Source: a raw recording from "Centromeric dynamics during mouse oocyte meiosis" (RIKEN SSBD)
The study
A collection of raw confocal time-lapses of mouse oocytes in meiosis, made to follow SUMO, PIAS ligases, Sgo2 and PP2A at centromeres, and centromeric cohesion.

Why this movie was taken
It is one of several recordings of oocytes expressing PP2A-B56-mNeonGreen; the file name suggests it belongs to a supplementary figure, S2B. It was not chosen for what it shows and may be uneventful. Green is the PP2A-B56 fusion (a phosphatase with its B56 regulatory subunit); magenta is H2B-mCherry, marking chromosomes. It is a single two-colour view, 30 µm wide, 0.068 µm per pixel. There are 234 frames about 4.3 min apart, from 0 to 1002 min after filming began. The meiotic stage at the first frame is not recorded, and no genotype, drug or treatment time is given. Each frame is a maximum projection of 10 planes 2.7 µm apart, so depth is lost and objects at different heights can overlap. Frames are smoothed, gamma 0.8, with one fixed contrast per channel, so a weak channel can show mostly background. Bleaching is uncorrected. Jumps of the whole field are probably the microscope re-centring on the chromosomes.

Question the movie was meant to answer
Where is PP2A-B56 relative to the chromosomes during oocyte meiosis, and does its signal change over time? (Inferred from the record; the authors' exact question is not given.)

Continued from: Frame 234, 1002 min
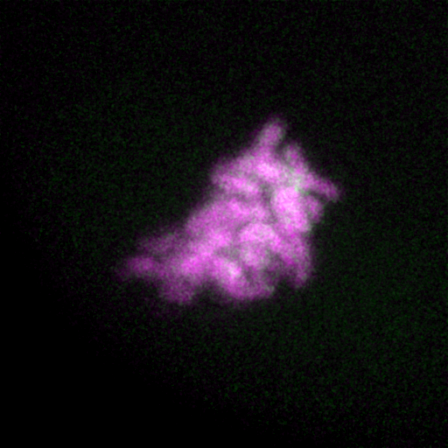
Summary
A mouse oocyte halves its genome by releasing arm cohesion in meiosis I while keeping pericentromeric cohesion until meiosis II. Sgo2-recruited PP2A-B56 is known to protect that remaining Rec8. This oocyte begins with uncondensed chromatin around a probable nucleolus and PP2A-B56 held out of the nucleus. The fusion floods in at about 34 min, marking germinal vesicle breakdown. The chromosomes condense at 39-56 min and are largely individual bivalents by 129 min. Bivalents align from about 181 min, implying a bipolar spindle, and form a band by 344 min. The array then turns, and at least one bivalent remains off the equator. Homologues separate at 417-421 min, and the midzone narrows by 469 min, very probably during first polar body extrusion. The retained chromosomes clump, then scatter by 503 min without decondensing, as expected when Cdk1 activity returns. They gather into a meiosis II array by 568 min and stay in one shifting group until 1002 min, consistent with Emi2-dependent metaphase II arrest. Spindle, membrane and cohesin were not labelled.

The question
The movie answers largely yes. PP2A-B56 is outside the nucleus until about 30 min. Faint chromosomal foci emerge at about 105-150 min, sit at bivalent tips where centromeres should lie, and rise from about 20 at 215 min to over 50 at 408-413 min. They drop sharply at 421-439 min as homologues separate, while intense PP2A-B56 appears at the midzone and midbody. Foci return at 477-482 min as the chromosomes scatter. In meiosis II the signal spreads along whole dyads and climbs: its ratio to H2B-mCherry rises about fourfold from 503 to 839 min, then stays flat. A second oocyte in the same set (L13) shows the same nuclear entry, rise, loss at anaphase and return. The fall at anaphase and the changing ratio argue against simple overlap from H2B-mCherry. Without a centromere marker the foci are very probably, not certainly, centromeric; bleaching, fluorophore maturation and projection limit exact amounts, and a cohesin-protecting role was not tested.

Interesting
1. Chromosomes lose PP2A-B56 foci at anaphase I and regain them at prometaphase II (421-503 min). Endogenous Sgo2 also leaves pericentromeres at meiosis I exit and returns later (PMC12436617). Confidence in the loss and return is high, in the cause low. Co-imaging Sgo2 and a centromere marker, with Sgo2 depletion, would test whether Sgo2 drives both steps. Whole-dyad signal in meiosis II needs an mNeonGreen-only control.

2. PP2A-B56 probably joins the central spindle and midbody (421-490 min), perhaps to oppose Aurora B during cytokinesis. Confidence in midzone location is high, in function low. Tubulin and Aurora B imaging, endogenous tagging and a B56 mutant unable to bind LxxIxE motifs would test this.

3. Two diffuse PP2A-B56 patches flank the bivalents and turn with them (215-413 min), so they very probably mark spindle-pole regions. Confidence is fairly high for location, low for role. Pericentrin co-imaging and brief nocodazole treatment would show whether they need microtubules.

4. Anaphase I begins with a bivalent still beside one pole (413-417 min), suggesting that the checkpoint tolerates misalignment. Its attachment and fate are unknown. Mad2 imaging, kinetochore tracking and chromosome counts in the egg, at several PP2A-B56 expression levels, would test for aneuploidy and for an effect of the fusion.

